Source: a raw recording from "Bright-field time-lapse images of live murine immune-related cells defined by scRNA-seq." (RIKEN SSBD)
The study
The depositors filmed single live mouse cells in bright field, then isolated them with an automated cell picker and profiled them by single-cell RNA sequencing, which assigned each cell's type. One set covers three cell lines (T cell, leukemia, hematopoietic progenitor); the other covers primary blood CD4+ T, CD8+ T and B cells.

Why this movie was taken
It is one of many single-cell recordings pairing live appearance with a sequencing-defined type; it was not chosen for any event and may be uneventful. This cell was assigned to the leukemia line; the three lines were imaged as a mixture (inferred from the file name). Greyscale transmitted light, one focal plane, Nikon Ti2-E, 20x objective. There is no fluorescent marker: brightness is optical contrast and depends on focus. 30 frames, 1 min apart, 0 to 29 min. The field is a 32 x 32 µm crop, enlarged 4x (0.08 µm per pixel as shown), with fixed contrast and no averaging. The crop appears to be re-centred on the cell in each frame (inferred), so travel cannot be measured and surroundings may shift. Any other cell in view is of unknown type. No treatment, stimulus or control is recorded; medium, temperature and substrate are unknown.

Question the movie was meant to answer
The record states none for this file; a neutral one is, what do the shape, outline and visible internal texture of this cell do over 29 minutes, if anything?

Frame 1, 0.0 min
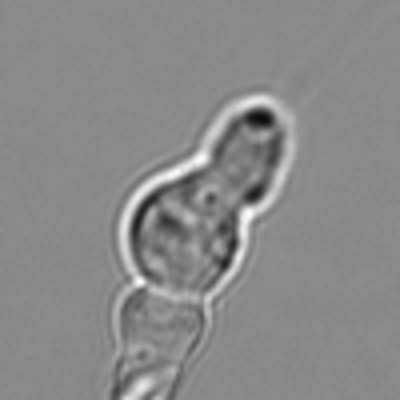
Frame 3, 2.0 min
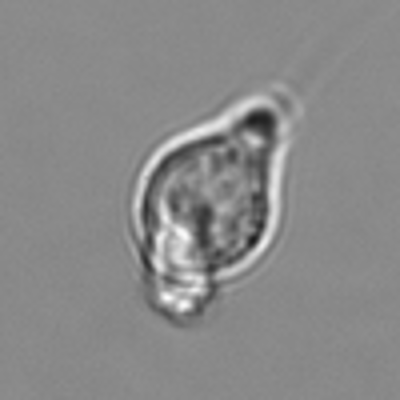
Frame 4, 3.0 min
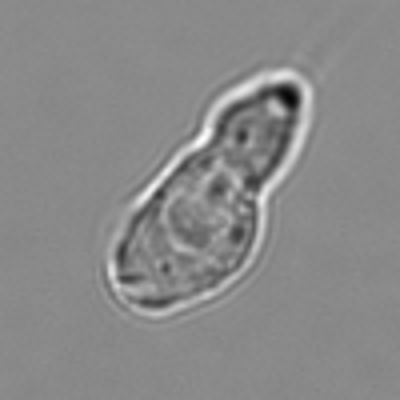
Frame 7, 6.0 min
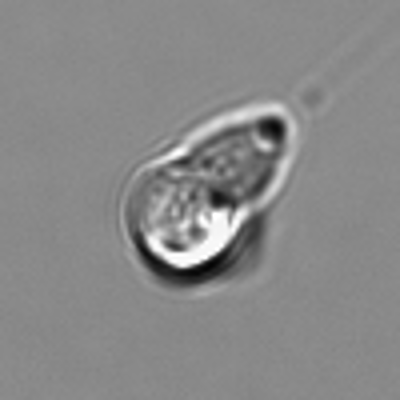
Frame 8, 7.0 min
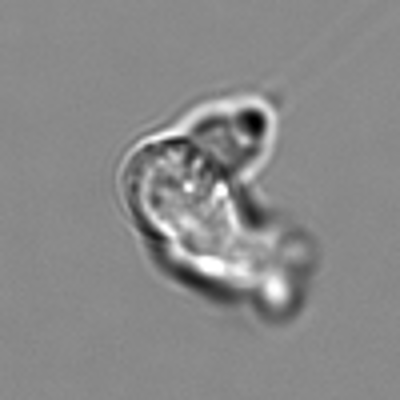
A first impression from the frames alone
One very dark body stays at the rear through every front collapse. Seen: a strongly dark spot, usually with a bright crescent beside it, stays at or next to the rear apex in all 30 frames, whether the rear is a necked cylinder, cone, wedge or knob. Inference: it is probably a dense object held in a uropod, such as a lysosome cluster, lipid droplet or ingested material. If so, this cell has a durable rear organiser or cargo site despite a front that keeps failing. Lensing by the curved tip could make part of the contrast.

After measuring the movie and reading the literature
A dense dot rides in the cell's tail
A crawling mouse leukemia cell shows one small dark, probably dense spot in its tail in every frame for 29 minutes while its front changes shape, and one of three other leukemia cells examined shows a similar one.

No focus series or marker exists for this cell, so what follows shows a discrete dark spot and infers a dense body. 

One spot about 1.3-1.5 um across sits at or beside the rear tip of this leukemia cell in 30 of 30 frames, 90-132 grey levels below background. Meanwhile the front changes from lobe to ruffle to out-of-focus mass. It is not always the darkest thing in the cell: in three frames a front or flank feature is darker. 

Body or lens? A rounded tip can darken by refraction alone, and the rear knob of another leukemia cell, plate1_15, reaches the same depth in frames 18-20. Depth therefore proves nothing. Shape separates them better. Compared with points at the same distance from the cell edge, the dot is darker than its darkest neighbour by more than 30 levels in 28 of 30 frames, while the knob, a diffuse ring, gives 3, 7 and 16. The darkest point in unpolarised cells passes that limit in 2-9 of 30 frames. From frame 23 the dot also lies 0.7-1.4 um off the tail midline, which a symmetric tip lens should not produce. The lens control is only three frames of one cell, and lensing probably adds contrast. 

Could processing create it? The frames are not averaged or spliced; fourfold bicubic enlargement smooths the outline of a spot only 4-5 native pixels wide, and clipping caps some depths, but neither would place a spot at the tail in every frame. Re-centred cropping hides travel. The depositors' fixed crop is an excerpt of one cell. 

Does it repeat? In plate11_9, also leukemia, a tail dot is clear in about 25 of 30 frames, often ringed and inside the wall. Plate1_15 and plate14_54 lack one. So the count is 2 of 4 leukemia cells, the two that keep a tail with trailing fibres. The T-cell and progenitor movies keep no tail, so lines cannot be compared. 

Identity is guesswork informed by literature. The nearest paper opened, PMC13503823, reports endo-lysosomes at the uropod of migrating T cells and vesicles holding position for up to five minutes; PMC8184920 reports lysosomes at the dendritic-cell uropod. A lipid droplet, ingested residue, midbody remnant or surface debris remain open. The first reader's 'rear organiser' is untested, and 'failing front' is not supported: trailing fibres fit ordinary crawling. 

The record does not mention the feature, and no source paper was found. What is new is small: a label-free, 29-minute view of one body held at the tail.

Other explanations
1) Lens effect of the curved tip alone, about 10%. For: equal depth in plate1_15's knob; dot at the apex in many frames before 23. Against: that knob is a diffuse ring with small excess (3-16) while the dot has median excess about 50; off-axis in frames 23-30. Limit: the lens control is 3 frames of one cell. 
2) Particle or midbody remnant on the outer surface, about 20% (a form of the dense-body reading). For: always against the edge; beads on trailing fibres in frames 7, 18, 24. Against: never outside the bright rim; plate11_9's looks internal. 
3) Thick tail standing out of plane, about 3%. Against: the tail keeps its contrast sign while the front inverts (frames 7-11). 
4) Different dots replaced between frames: not strictly excluded at 1-min spacing; only one tail candidate per frame with steady depth.

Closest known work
Nearest: PMC13503823 (passages opened). Same: endo-lysosomes accumulate at the uropod of migrating mouse CD8 T cells, and vesicles containing labelled CCL19 kept position for up to five minutes. Differs: dyes and FIB-SEM, T cells, shorter hold. 
PMC8184920 (passages opened): lysosomes go to the uropod and rear of migrating dendritic cells, with Lamtor1 supporting myosin II; fluorescent label, other cell type. 
PMC7010256 (passages opened): human CLL leukemia cells form a uropod enriched in CD50; no dense body in the passages read. 
PMC8487646, PMC12152492 (abstracts only): lysosomes, myosin II and migration. 
Searches for midbody remnants or ingested bodies in leukocyte uropods found nothing matching. 
Left as new: only a label-free view of one discrete body staying at the tail for 29 min in a leukemia-line cell.

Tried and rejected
Curvature-apex offset: confused by trailing fibres. Darkness against curvature pooled over movies: did not separate the main movie from others, a null result against a simple 'darker than any tip' claim; the later equal-edge-distance test does separate it. Hand-chosen front points as a lens control: withdrawn as evidence, because darker points exist elsewhere in the cell (66-130). Mirror test: kept only for frames 23-30, because picking the darkest point biases it, the ray method mis-hits the outline in frames 8 and 11-13, and some mirror points fall on the rim. Automatic dot ranking in plate11_9: picks front features, so dots were seeded by eye; measurements in frames 8-10 unreliable. Comparison between cell lines: not testable.

